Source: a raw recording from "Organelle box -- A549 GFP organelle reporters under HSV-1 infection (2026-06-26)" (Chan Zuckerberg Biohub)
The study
Live A549 human lung adenocarcinoma cells, each well carrying one GFP-tagged organelle marker, are left uninfected or given mCherry-tagged herpes simplex virus 1 (HSV-1) at MOI 3 and imaged on a spinning-disk confocal every 3 hours.

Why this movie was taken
It is one of 32 infected fields (wells B5, C5) filmed with this marker, alongside 9 uninfected fields (well A5); it was not chosen for what it shows and may be uneventful. Top left: GFP-tagged G3BP1, a marker for stress granules (maximum projection that may not span the cells' whole depth). Top right: label-free phase reconstructed from brightfield, one plane. Bottom left: virus mCherry, which reports infected cells, one plane. Bottom right: Hoechst (DNA), one plane. Seven frames, at 0, 3, 6, 9, 12, 15 and 18 h after virus was added; 0.352 µm per pixel. Contrast is fixed, fluorescence is shown with gamma 0.7, and the brightest parts can saturate. Bleaching, drift and focus are not corrected. Cells can move, divide or detach unseen between frames. Fields of one well may overlap and are not independent replicates.

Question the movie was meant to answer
Do G3BP1 distribution, cell shape, nuclear DNA staining and viral mCherry signal change over 18 h after HSV-1 is added, and if so when and in which cells?

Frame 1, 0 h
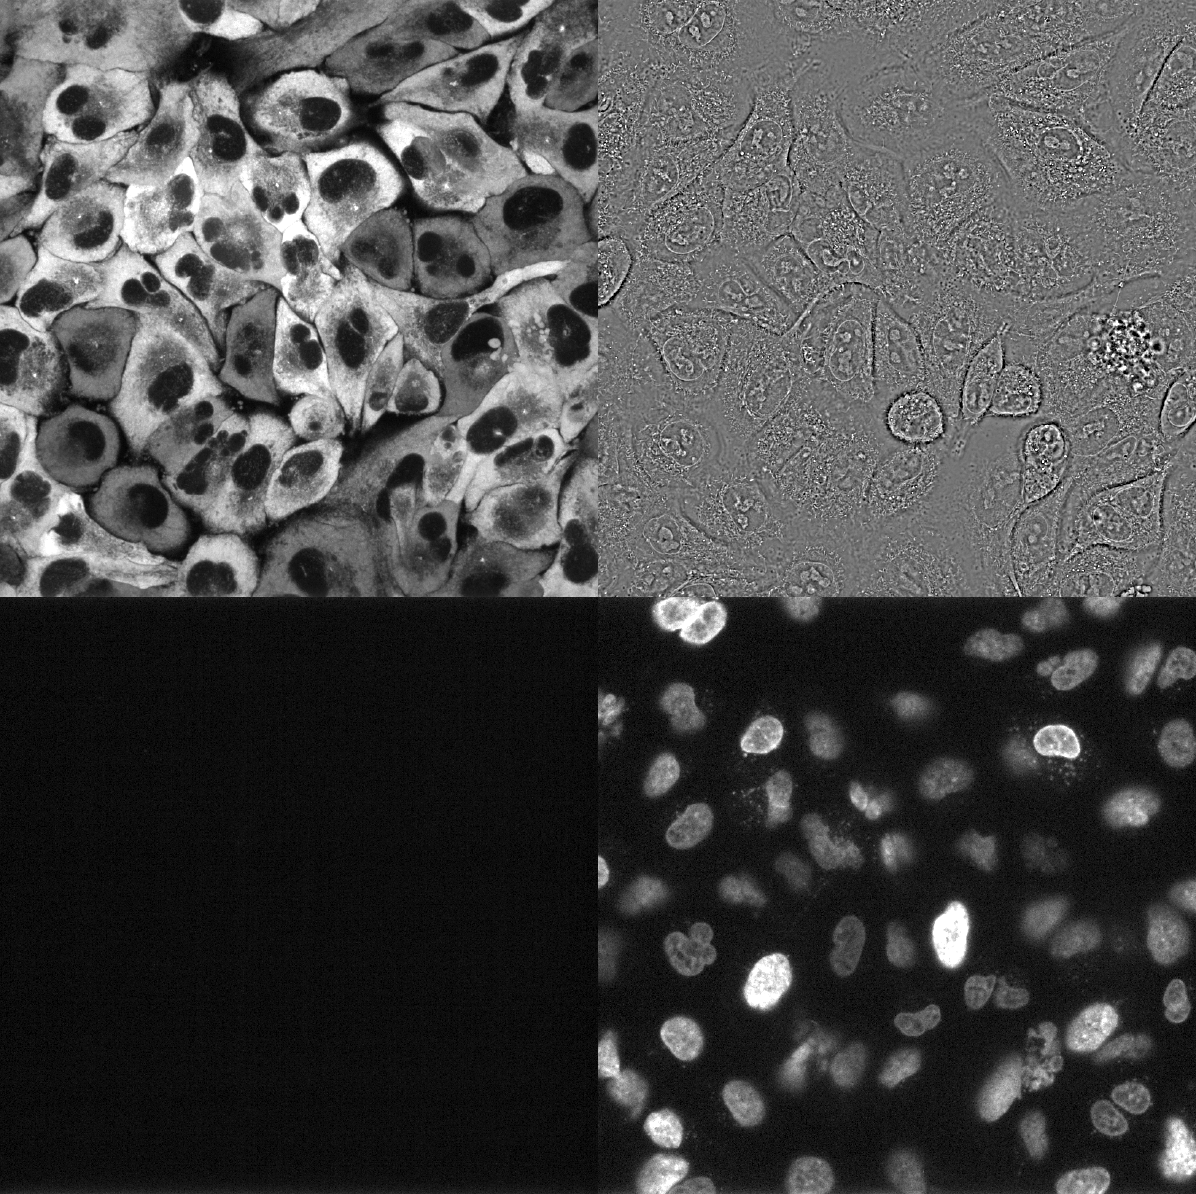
These A549 cells form a nearly confluent epithelial sheet, and G3BP1 sits where an RNA-binding protein should in unstressed cells: spread through the cytoplasm and excluded from nuclei, which stand out as dark ovals. G3BP1 normally binds mRNA in a dispersed state. When translation initiation stalls, for example after eIF2α phosphorylation by the double-stranded-RNA sensor PKR, it condenses with untranslated mRNA into stress granules. HSV-1 generates such RNA but is known to counter this response, through ICP34.5, Us11 and the RNA-degrading protein vhs, so the experiment asks which side prevails in each cell.

At this point stress granules are essentially absent. A few cells hold isolated bright specks, and one has smooth round bodies beside its nucleus, but neither resembles a field of granules. The cells differ widely in G3BP1 level, probably through unequal reporter expression. No cell shows viral mCherry, as expected before viral genes are expressed, so infection cannot yet be assigned to any cell.

Many nuclei are lobed or split into several pieces, and Hoechst brightness varies greatly; this irregularity precedes infection and must not later be credited to the virus. Most cells are flat and spread, with a few rounded ones and one coarse, vesiculated cluster that is probably a dying cell.

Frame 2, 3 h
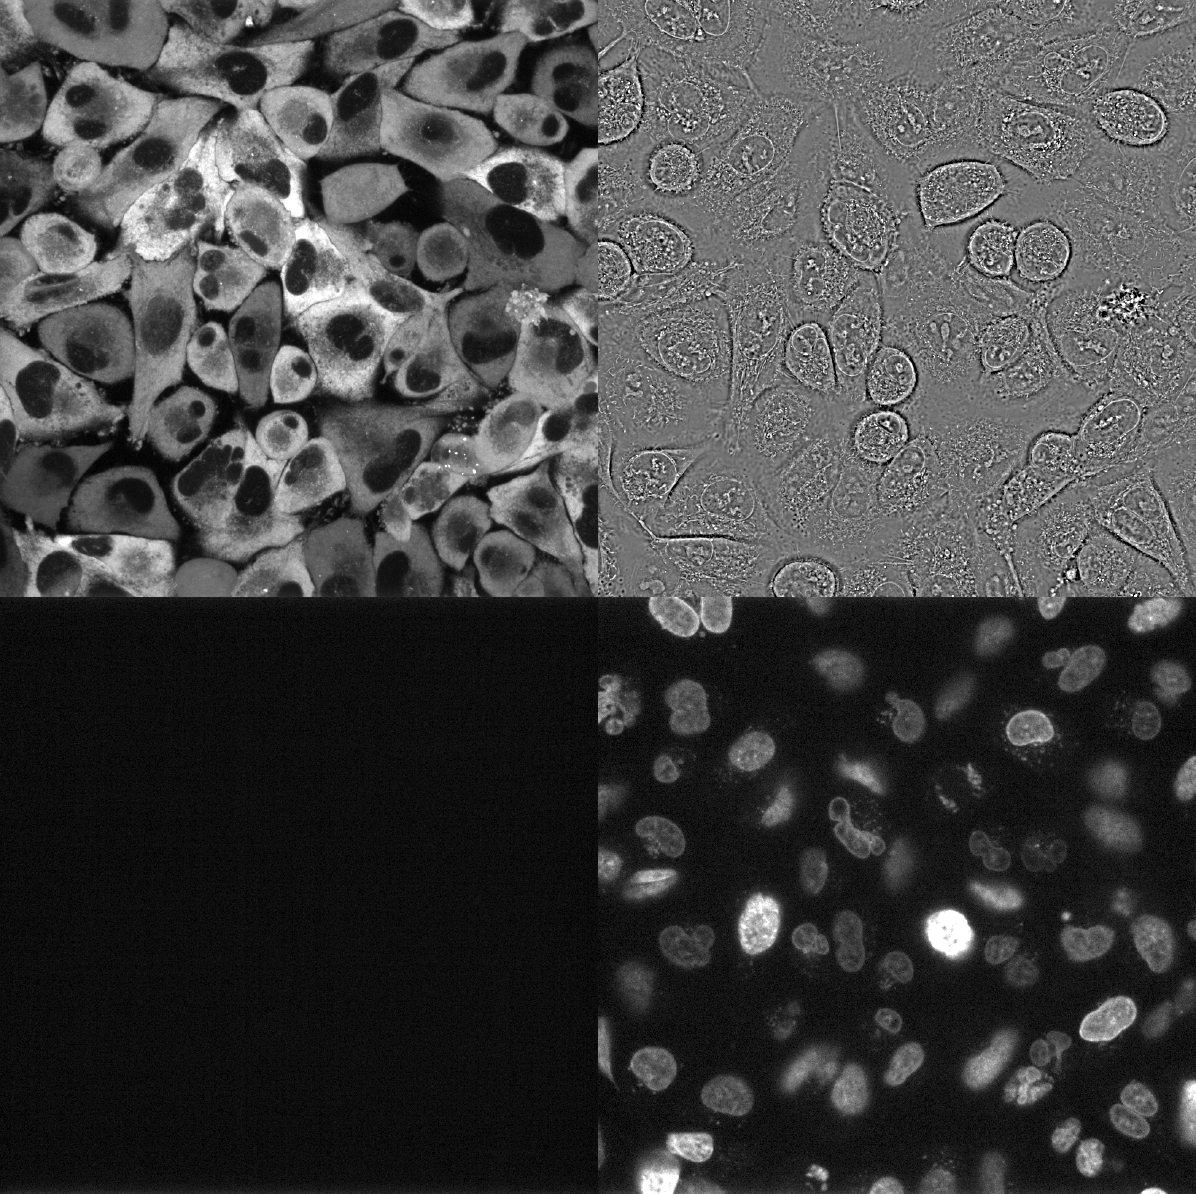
The sheet is loosening: many A549 cells pull in their edges and some round up, opening dark gaps between neighbours and leaving G3BP1-containing specks on the vacated ground, probably cytoplasm shed at retracting margins. Early HSV-1 activity could weaken adhesion and reorganise the cytoskeleton. Handling or imaging stress is a weaker explanation, because uninfected cells filmed alongside stay flat and spread into open ground over the same interval, although they come from a single, sparser well. No cell yet shows viral mCherry, so the rounding cannot be assigned cell by cell; nor does its absence rule out early infection with too little reporter to detect.

G3BP1 stays dispersed in nearly every cell, so retraction occurs without general stress granule assembly. The exception is a small rounded cell toward the lower right of the sheet with several discrete bright foci, a candidate stress granule response, though these could be aggregates in a sick cell.

At least one cell is dividing: its Hoechst-stained chromatin forms two separated plates, as in anaphase, and G3BP1 fills the cell without a nuclear shadow because the nuclear envelope has broken down.

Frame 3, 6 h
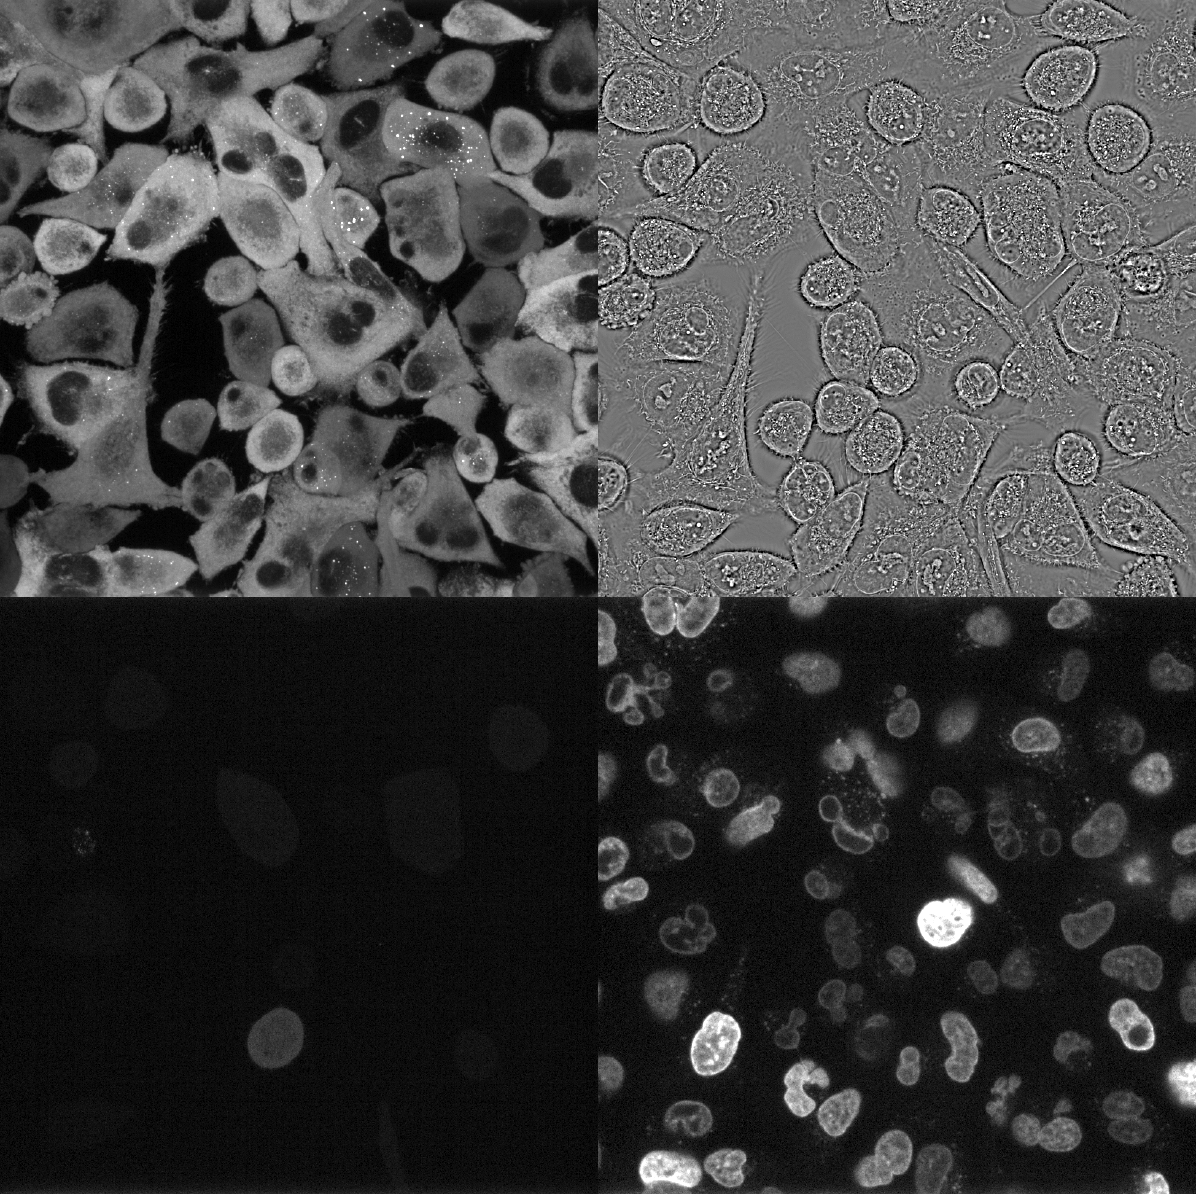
Infection becomes visible as viral mCherry appears, brightest in one rounded cell below the centre of the sheet and faint in about a dozen others, so viral gene expression is out of step between cells. About half of these are rounded and the rest spread, oval or spindle-shaped, while many equally round cells lack detectable mCherry, so rounding and reporter level are only loosely coupled. Retraction has opened wide gaps, and one cell keeps a long, fringed process along a gap.

G3BP1 now condenses into clustered foci in a minority of cells, about nine. Nearly all lie in cells at background mCherry, while the brightest mCherry cell and most faint ones keep G3BP1 diffuse; one small faint cell does carry foci. Possibly PKR has halted translation, and with it reporter synthesis, in foci-bearing cells, while viral antagonists keep granules from forming in the others. Uninfected fields show no comparable clusters, so exposure to virus probably lies behind them. They need not all be stress granules: in A549 cells RNase L activation also makes small G3BP1 bodies (PMC7008361).

Hoechst rims now outline over a quarter of the nuclei, up from under a tenth, mostly in cells without clear mCherry. Chromatin reorganisation by early infection may therefore precede visible reporter, although rounding and focus also affect the rim.

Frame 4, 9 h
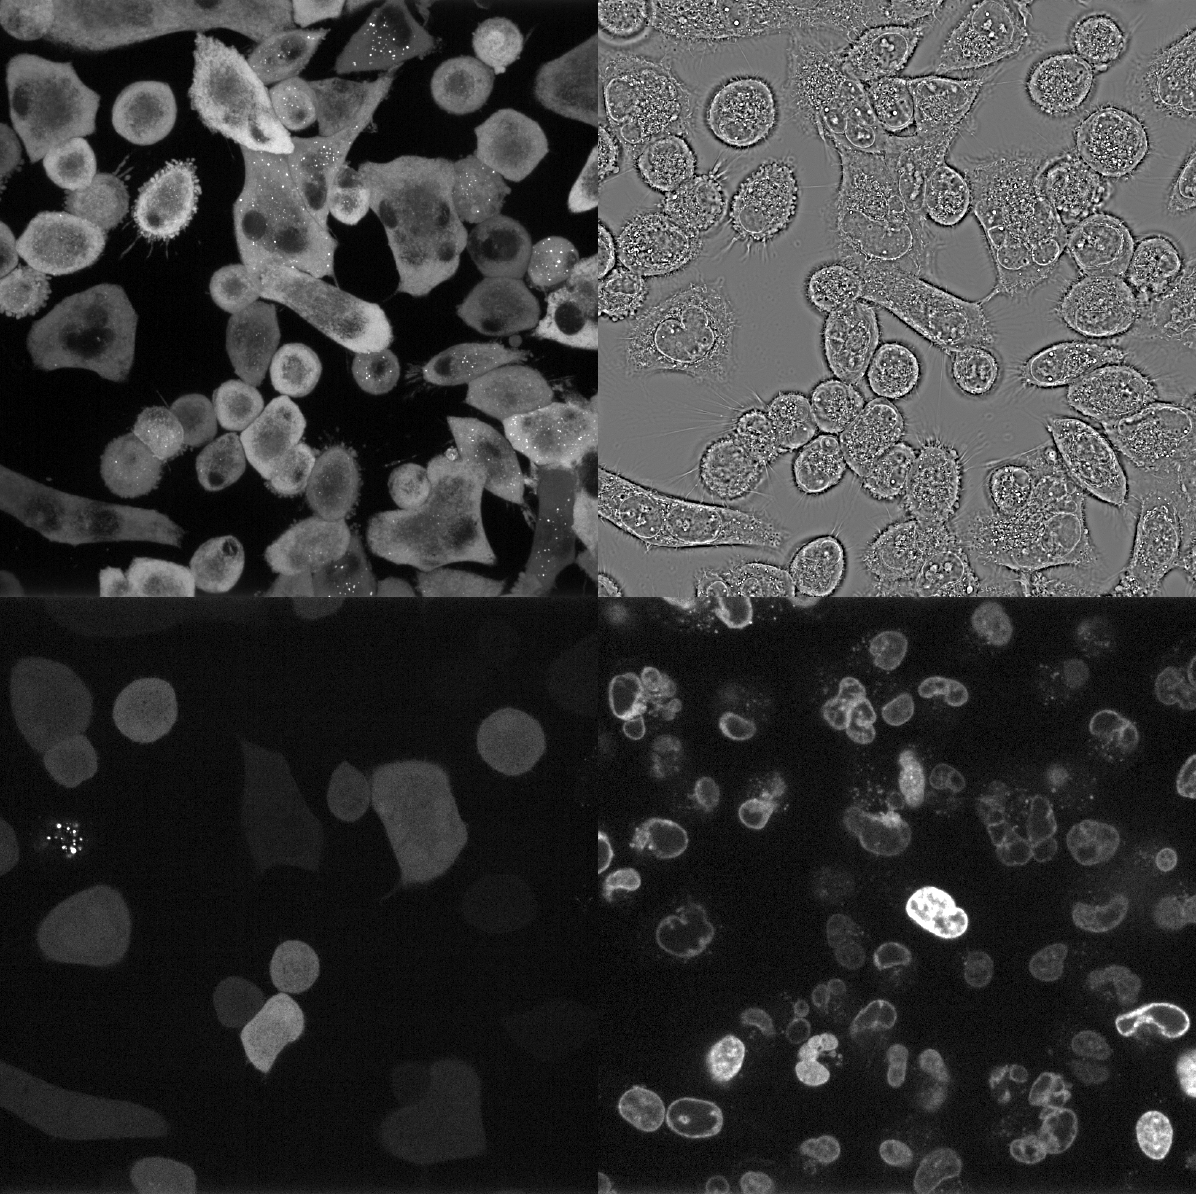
HSV-1 gene expression has moved well into its productive phase: mCherry now clearly fills about twenty cells, with a few more just above background, spread and multinucleate as well as rounded, so rounding is not required for reporter expression. The sheet has broken into islands as the cell-free area roughly doubles to about 40% of the field; one formerly spread, unlabelled cell has contracted to an oval ringed by spikes, probably retraction fibres still anchored to the ground.

The split seen earlier holds. The brightest mCherry cells keep G3BP1 diffuse, while foci sit mostly in cells with little or no mCherry, though one large faint cell carries sparse foci. This fits viral suppression of granules once expression is high, or translational arrest limiting the reporter; neither is proven.

In an elongated binucleate mCherry cell, one nucleus shows Hoechst at the rim around a paler interior, consistent with a replication compartment displacing chromatin, while its neighbour in the same cytoplasm remains largely patchy. The two nuclei are thus at different stages. A strongly rimmed nucleus in a foci-bearing cell with barely detectable mCherry warns that low mCherry need not mean uninfected. One rounded cell has punctate rather than diffuse mCherry, possibly vesicular or aggregated material.

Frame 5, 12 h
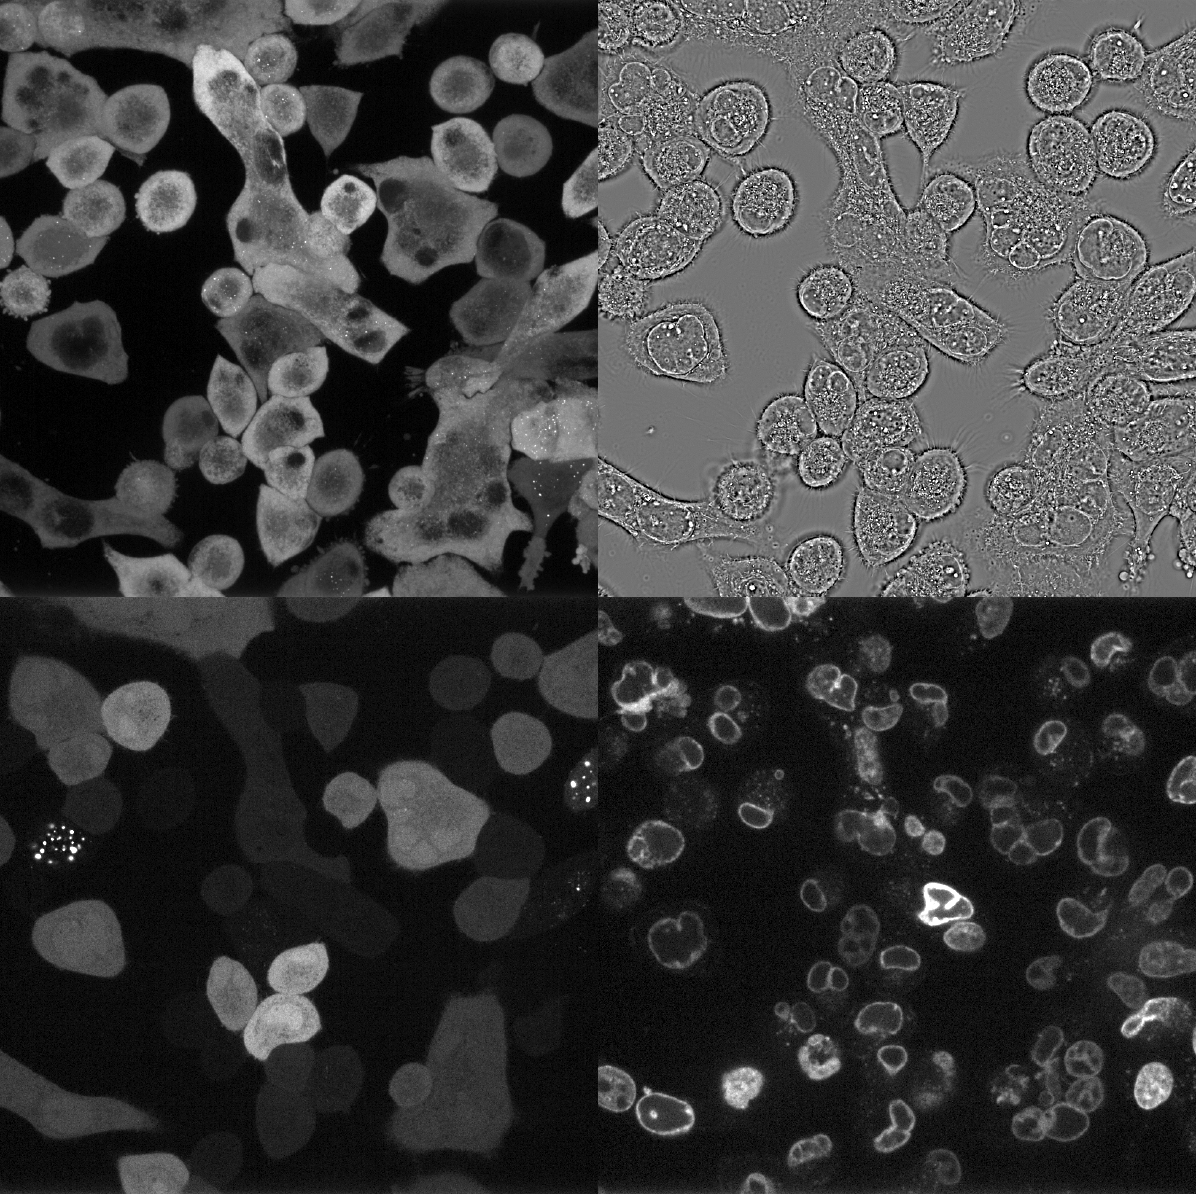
Infected cells begin to merge. At 9 h a bright-G3BP1 cell without clear mCherry, a large faintly mCherry-positive binucleate cell and a dark neighbour carrying foci were separated by borders. Now they form one long body above the centre: G3BP1 grades smoothly from its bright upper end, and mCherry is about equal throughout, including the formerly dark parts. This mixing of two cytoplasmic labels fits fusion driven by HSV-1 glycoproteins, although the 3 h gap hides the act itself. At lower right a spread mCherry cell has also enlarged into ground beside it that held a dark neighbour, possibly another fusion.

HSV-1 gene expression has also spread to most of the field, and many previously dark cells carry a faint signal from slow primary infection, new virus or shared cytoplasm. The spiked oval cell has rounded, lost most of its fringe and gained faint mCherry.

G3BP1 foci have fallen sharply, from about ten cells to about three. In the merged body, dilution or incoming viral antagonists could have dispersed them; ordinary turnover is another possibility. Foci persist in a low-mCherry group on the right, and a rounded faint cell has gained some.

In the elongated central cell, now faintly mCherry-positive, a bright nucleus has changed from patchy chromatin to a rim with internal strands, probably as replication compartments expand. Rounding is partly reversible: some rounded cells in the central cluster, including mCherry-bright ones, have become angular and re-spread.

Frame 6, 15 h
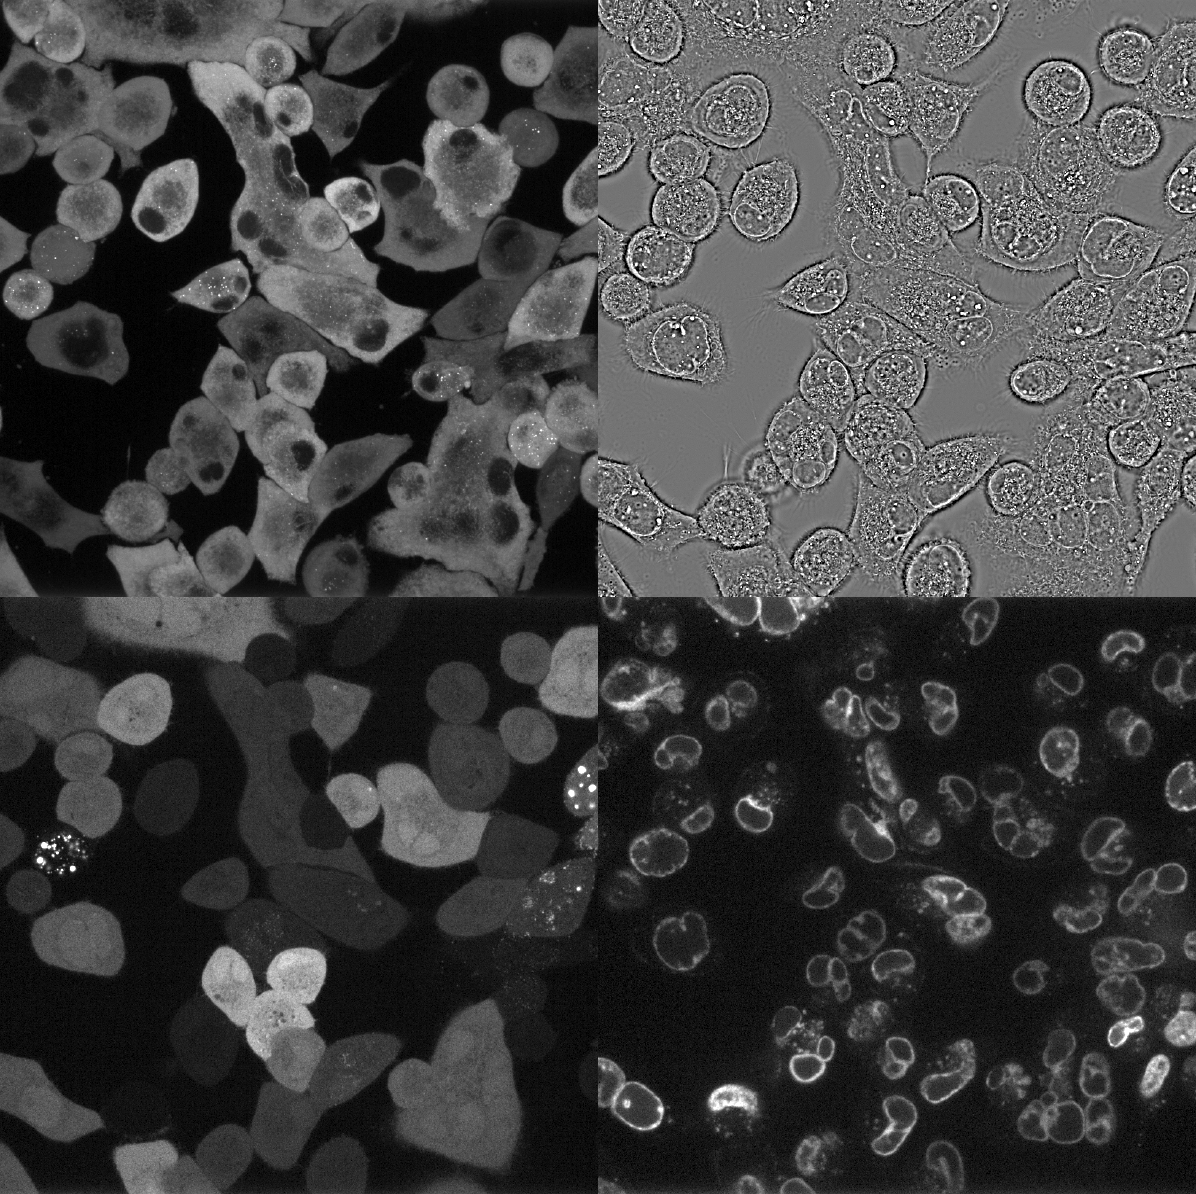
HSV-1 gene expression keeps advancing in the late cells: mCherry rises in the long merged body above centre, the triangular cell beside it and several rounded cells, leaving few cells dark. Productive infection is thus still staggered rather than synchronous.

Re-spreading has become widespread. A round cell beside the bright central cluster is now elongated, and another at upper right has spread a ruffled edge over its neighbour; both gained mCherry. Early rounding therefore looks like a transient cytoskeletal state rather than commitment to detachment. Since uninfected fields show no comparable wave of rounding, it is more likely part of infection than an unrelated stress.

G3BP1 foci are returning, from about three cells at 12 h to about nine, and most now lie in mCherry-positive cytoplasm, unlike the early foci. The small round cell left of centre has become teardrop-shaped and gained foci while its mCherry rose, so any translational arrest there is probably incomplete. A fringed cell with barely any mCherry has contracted into an oval with bright foci, perhaps newly infected. The brightest cells still keep G3BP1 diffuse. Late viral transcripts forming double-stranded RNA could be triggering a second response, but nothing here reports RNA.

Many nuclei remain rimmed. Punctate mCherry has increased in a right-hand cell; its nature is unclear.

